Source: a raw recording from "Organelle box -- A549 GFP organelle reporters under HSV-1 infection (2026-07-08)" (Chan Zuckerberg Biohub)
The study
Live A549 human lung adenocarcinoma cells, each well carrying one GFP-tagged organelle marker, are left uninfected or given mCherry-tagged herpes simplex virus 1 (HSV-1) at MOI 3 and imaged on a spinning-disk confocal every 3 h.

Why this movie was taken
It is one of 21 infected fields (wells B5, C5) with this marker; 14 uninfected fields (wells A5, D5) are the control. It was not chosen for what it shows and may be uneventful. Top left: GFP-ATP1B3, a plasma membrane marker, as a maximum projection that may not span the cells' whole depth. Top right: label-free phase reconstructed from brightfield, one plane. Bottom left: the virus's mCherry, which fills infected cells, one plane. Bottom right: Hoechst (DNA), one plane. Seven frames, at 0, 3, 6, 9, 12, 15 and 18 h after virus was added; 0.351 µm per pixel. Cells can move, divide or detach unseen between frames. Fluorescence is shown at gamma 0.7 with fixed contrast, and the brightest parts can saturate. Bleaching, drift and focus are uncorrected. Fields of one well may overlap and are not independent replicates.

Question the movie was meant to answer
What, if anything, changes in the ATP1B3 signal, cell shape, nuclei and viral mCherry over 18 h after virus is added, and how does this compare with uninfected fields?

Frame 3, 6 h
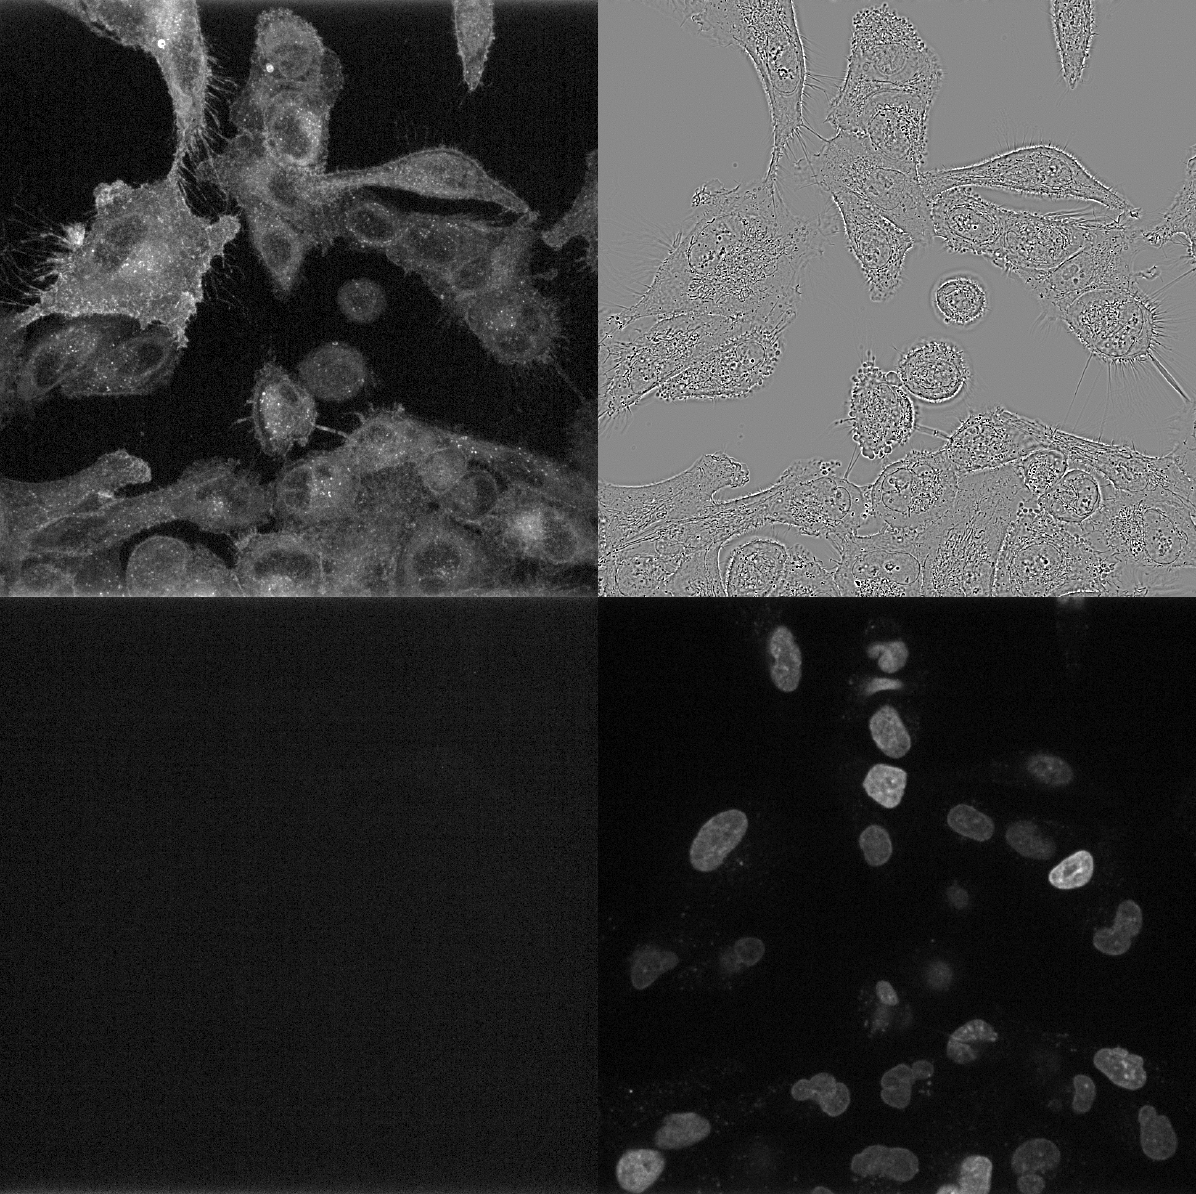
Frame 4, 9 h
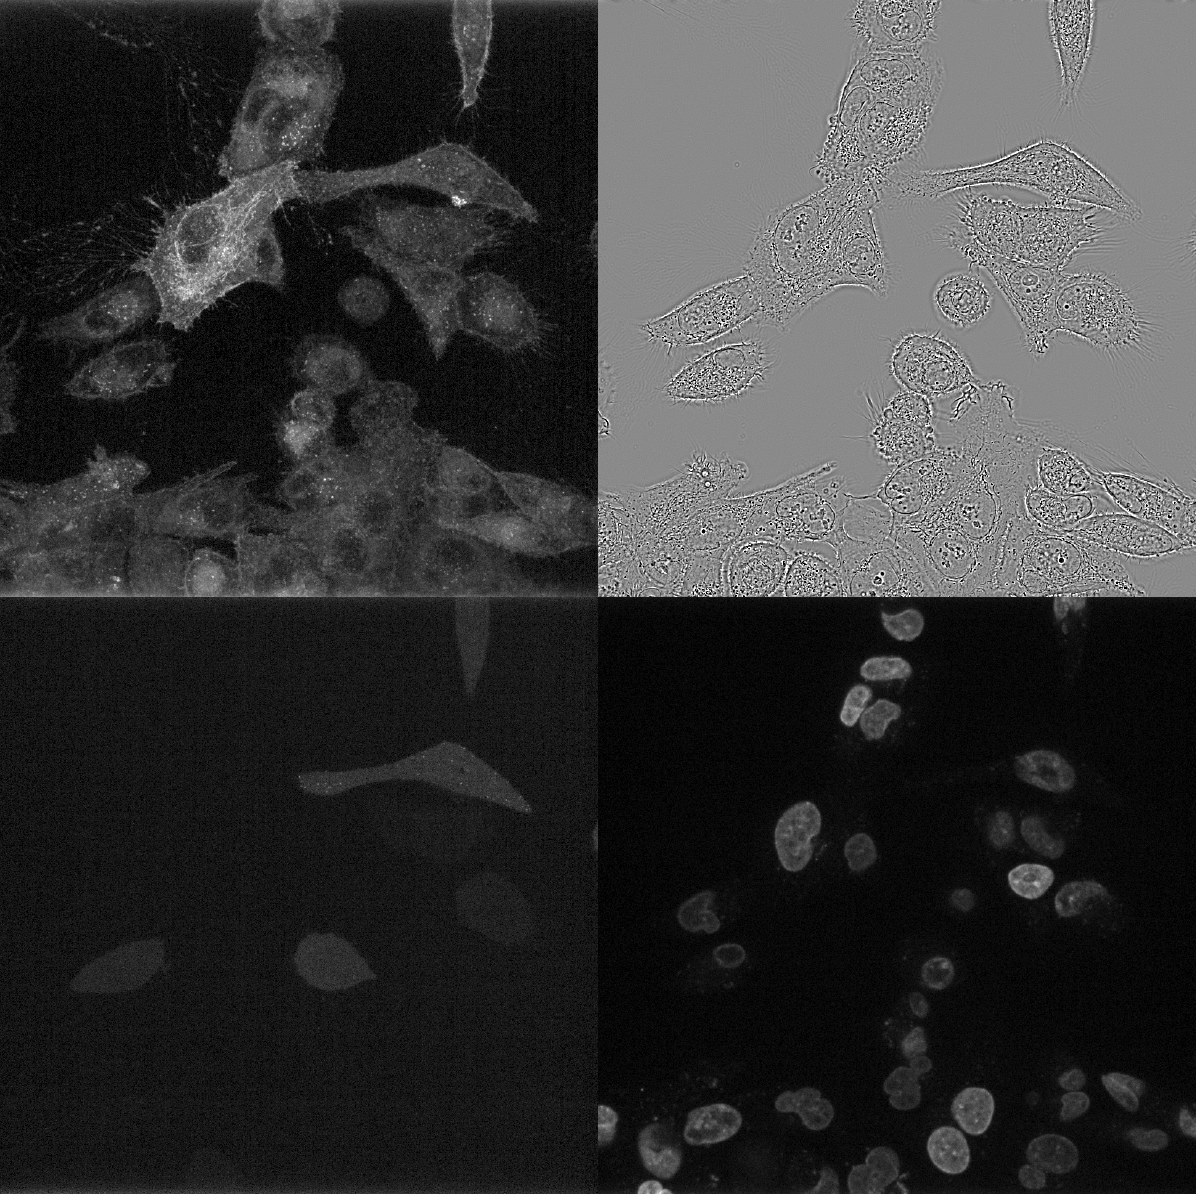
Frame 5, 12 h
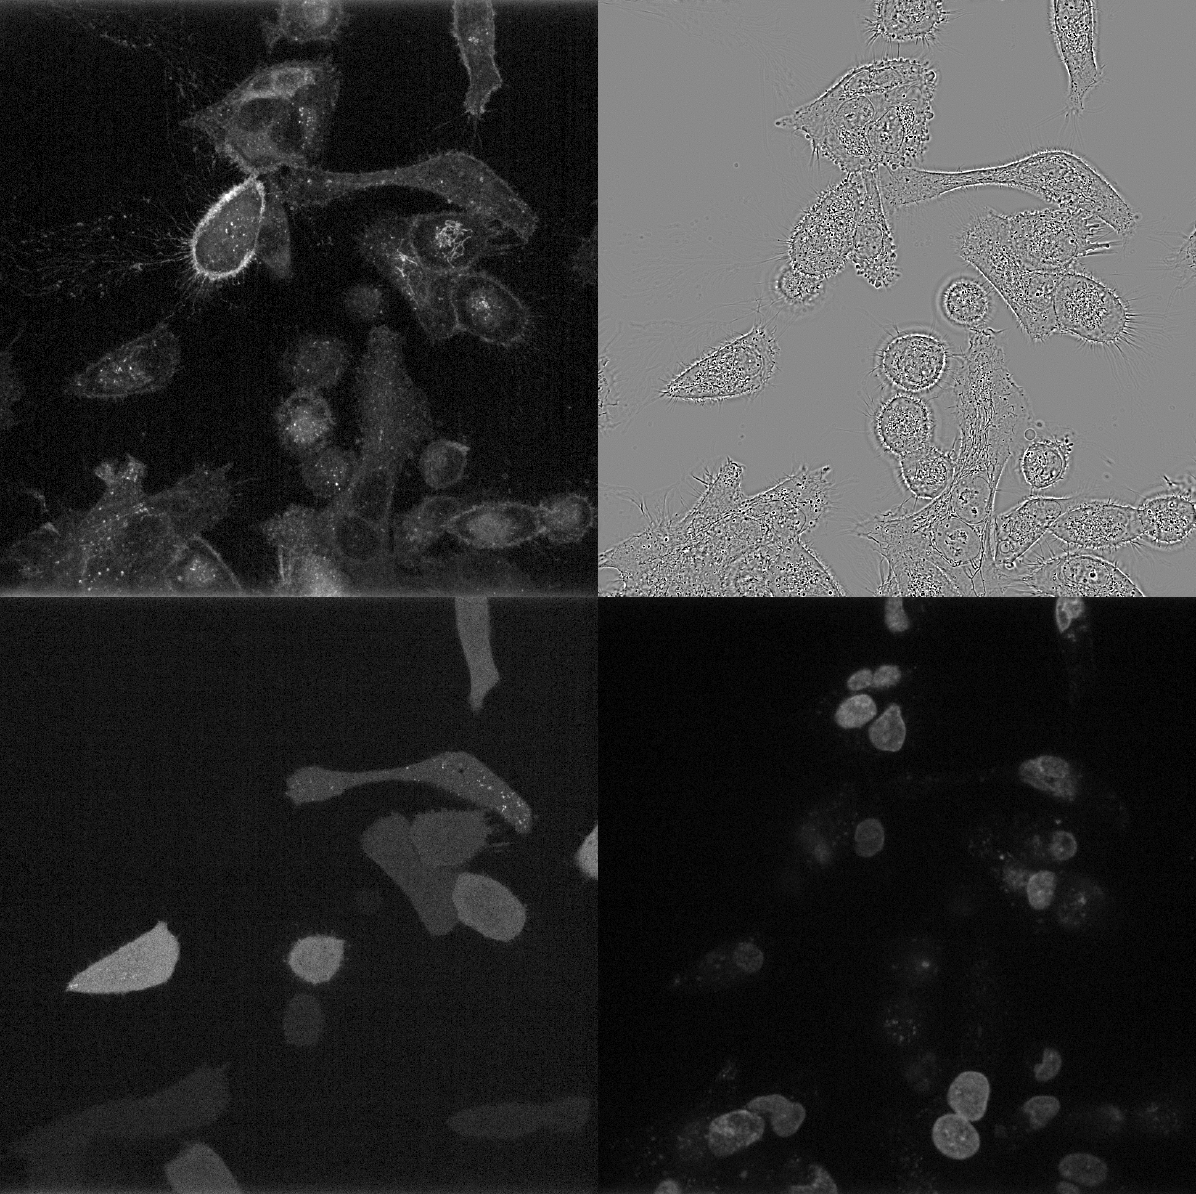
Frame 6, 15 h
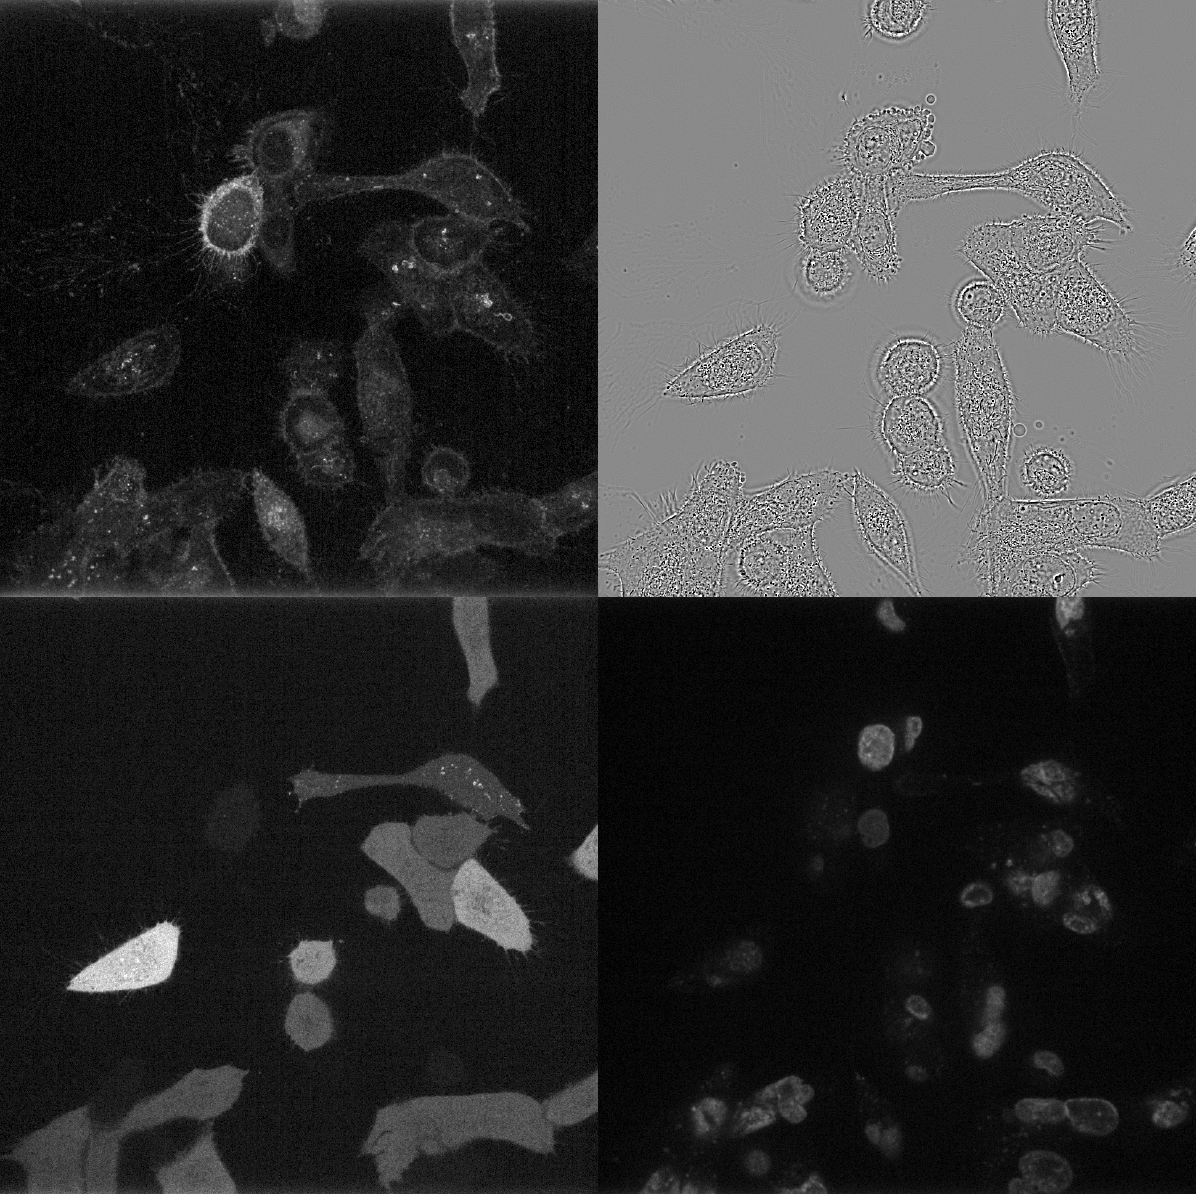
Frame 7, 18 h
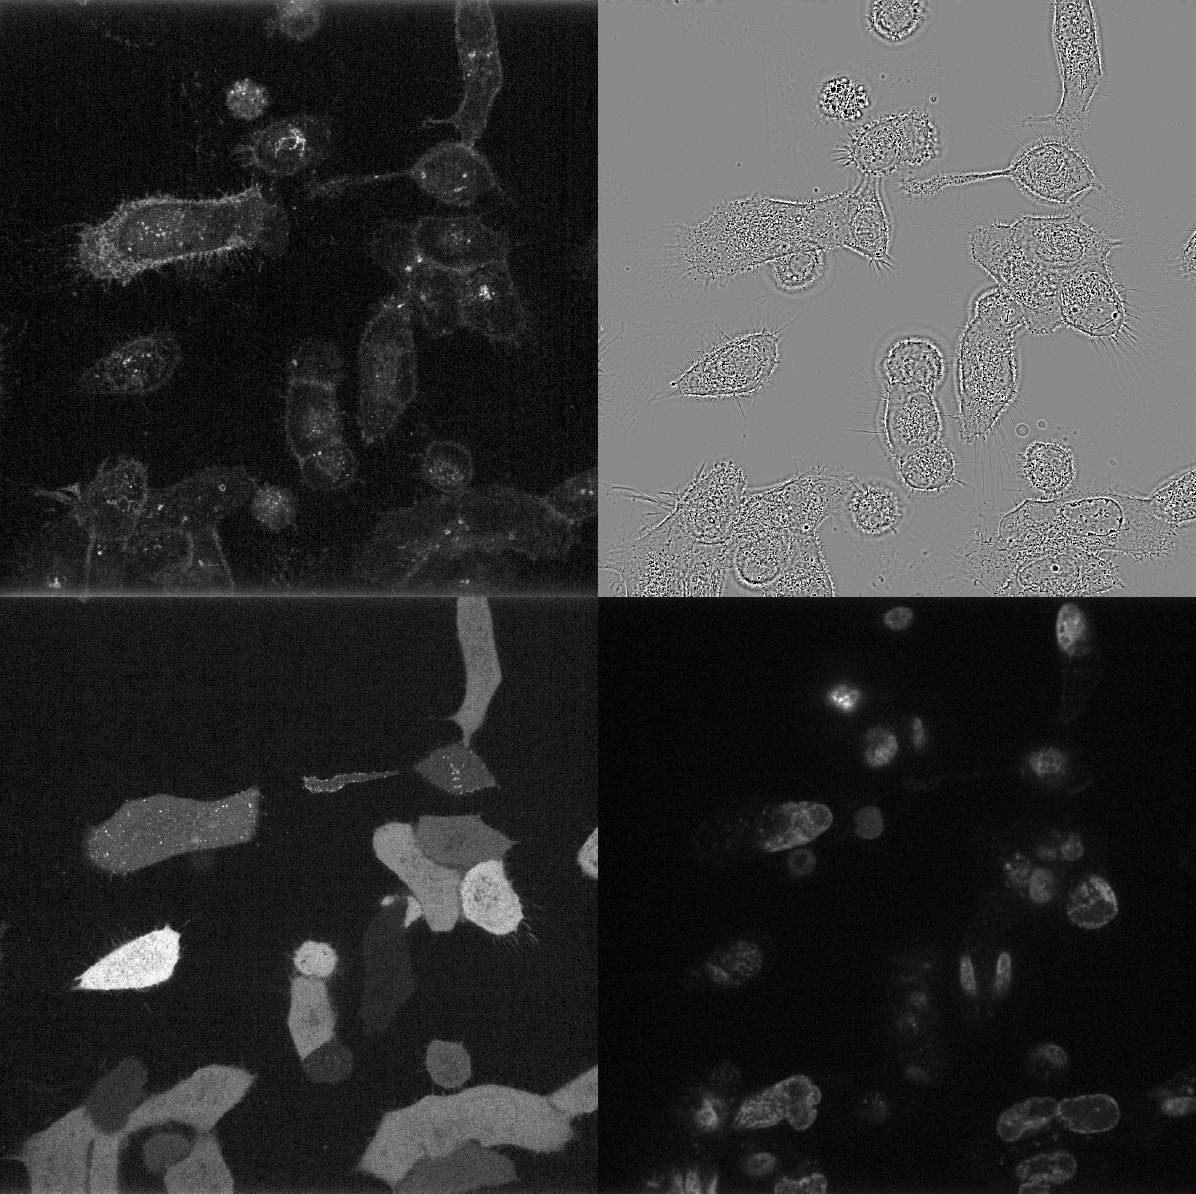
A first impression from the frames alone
An infected cell contracts to a bright-rimmed oval and later re-spreads while its viral reporter rises. Seen: the cell is spread at 9 h, a compact oval with a bright ATP1B3 rim at 12-15 h, and an elongated spread cell at 18 h. mCherry is absent at 12 h, faint at 15 h and strong at 18 h. Established: HSV-1 cell rounding is usually treated as a progressive cytopathic change. Inference: early contraction and late rounding may be different processes, and this cell can still rebuild adhesions while viral products accumulate. Ordinary motility is possible in a single cell. Its identity rests on its bright ATP1B3 and position.

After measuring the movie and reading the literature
One herpes-infected cell shrinks, then spreads again
One herpes-infected lung cell shrank to well under half its area, stayed compact for two pictures 3 h apart, then flattened out again as the virus's red protein rose; 4 more of 27 compact cells in three infected fields also clearly re-spread, while about half (14) did not.

Tests this claim needs and lacks: tracking every few minutes, mock-treated sparse uninfected cells, actin or adhesion markers, and a contractility inhibitor. None can be run here. Two that could be run were added: a count of compact cells and a fixed-threshold check. The count narrows the claim.

A strongly ATP1B3-positive A549 cell beside the gap is broad at 6 h, a compact oval at 12-15 h and an elongated flat cell at 18 h. Its footprint goes 2297, 1688, 801, 694, 1503 µm². At any single threshold it falls to 0.32-0.39 of its 9 h area by 15 h, then grows 1.5- to 2.2-fold. mCherry is hardly above background at 12 h, faint at 15 h and strong at 18 h. The first reader's description is right.

It is very probably one cell: it keeps its brightness, its small-nucleus neighbour and its round companion. Its nucleus leaves the single Hoechst plane at 12-15 h and returns at 18 h, as expected if it thickened and re-flattened. The bright rim may simply be a projected side wall. Two compact frames and one later nucleus argue against mitosis, though chromatin was unreadable when it was compact.

Is this common? Of 27 compact cells followed by eye in three infected fields from two wells, 5 clearly re-spread, 8 were slight or ambiguous and 14 did not. Only three (the target and cells A and B in B5_11) show the whole spread-compact-spread sequence; A goes 479, 297, 475 µm² and B 349 to 561 µm². One spread red cell rounded late. So reversibility is a minority behaviour beside lasting rounding.

In two uninfected fields, rounded cells had mitotic chromatin, and open-edge cells in A5_5 stayed spread to 9 h. Cover rose in both controls and fell in all three infected fields. This favours infection as the cause of contraction, but no uninfected cell as isolated as the target was tested.

The record reports none of this. The nearest paper opened is on vaccinia, whose infected cells contract and then re-spread (PMC5425256). HSV-1 papers describe rounding as following late-gene onset (PMC7948757) and pUL7-pUL51 as slowing it by stabilising focal adhesions (PMC5215335). What is left as new is a small one: the sequence in three HSV-1-exposed A549 cells. I found none in print in ten title-and-abstract searches.

Seen: a few cells contract and re-spread as reporter rises. Untested: viral cause, adhesion rebuilding, and whether this is separate from late rounding.

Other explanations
1) Identity swap: needs dense tracking, which cannot be run. Against: landmarks, marker brightness, faint-red oval at 15 h. About 4%.
2) Mitotic rounding with failed division. For: rim and fibres look mitotic; chromatin is unreadable at 12-15 h; uninfected cells do round and re-spread in mitosis (A5_5, metaphase plates at 6 and 15 h). Against: compact in two frames 3 h apart, one large nucleus and no daughter. About 8%.
3) Ordinary motility or loss of neighbours, unrelated to virus. For: n=1 with 3 h steps, cell at a gap. Against: A5_5 had open edges early (phase cover 0.66-0.78 over 0-9 h), and its edge cells stayed spread. Its late frames and D5_7 are near confluent, so uninfected cells as isolated as the target were not tested. About 20%.
4) Inoculum or handling stress at 3-9 h: no mock-inoculum record, so cannot be excluded. About 5%.
5) Imaging: max projection of a tall cell can itself brighten the rim, so the rim is not evidence of ATP1B3 recruitment. Projection cannot make the footprint halve and double; phase (a separate single plane) shows the same outline. mCherry is one plane, so its fold rise may be overstated; other round cells are red in that plane. No averaging in time; seven frames 3 h apart could hide intermediate contractions.

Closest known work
Nearest: PMC5425256 (opened): vaccinia contracts HeLa cells, maximum about 3 h 40 min, 'after which time infected cells begin to respread', tracking loss of viral F11. Same: contraction then re-spreading of infected cells. Different: poxvirus, much earlier, viral factor identified. Left as new here: the same sequence in 3 HSV-1-exposed A549 cells that all became mCherry-positive.
PMC5215335 (opened): HSV-1 pUL7-pUL51 at focal adhesions keeps infected cells attached; deletion viruses round up faster. Slower rounding, not recovery, in the passages read.
PMC7948757 (opened): live HSV-1 staging; cells start to round at stage 3 and are round at stage 4. Opposite order to this cell.
PMC6249643 (opened): vaccinia but not HSV oscillates in cell volume; HSV-1 cytopathic effect from 8-10 h in HeLa; cites early rounding and late flattening for vaccinia. Volume, not footprint.
PMC13431605 (opened): HSV-1 US3 and F-actin; no re-spreading in passages read.
PMC5676043 (opened): single-cell HSV-1 tracking of motility and shape; no contraction-recovery in passages read.
PMC5686157 (abstract only): MCMV M25 and rounding.

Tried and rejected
First watershed of A-D leaked into neighbours; replaced by thresholds inside hand-drawn limits, still poor for C and D. Phase-correlation drift vectors were inconsistent and GFP zeros may reflect a fixed edge stripe, so fixed phase specks were used. C5_2 unusable.

Results against the reading: 14 of 27 compact cells did not re-spread and 8 were ambiguous; one edge cell in B5_11 elongated at 12-15 h and was compact again at 18 h; one spread red cell in the main field rounded between 15 and 18 h; D grew only 1.2-fold; at the highest fixed threshold the target's recovery is only 1.5-fold; GFP and phase cover disagreed at 18 h in B5_11 (0.55 vs 0.50); B5_6 phase cover still fell to 18 h (0.71 to 0.67), so no field-wide recovery. The 28-cell list and scoring were by eye, unblinded and not exhaustive. In an earlier draft I claimed C and D as full repeats; withdrawn.

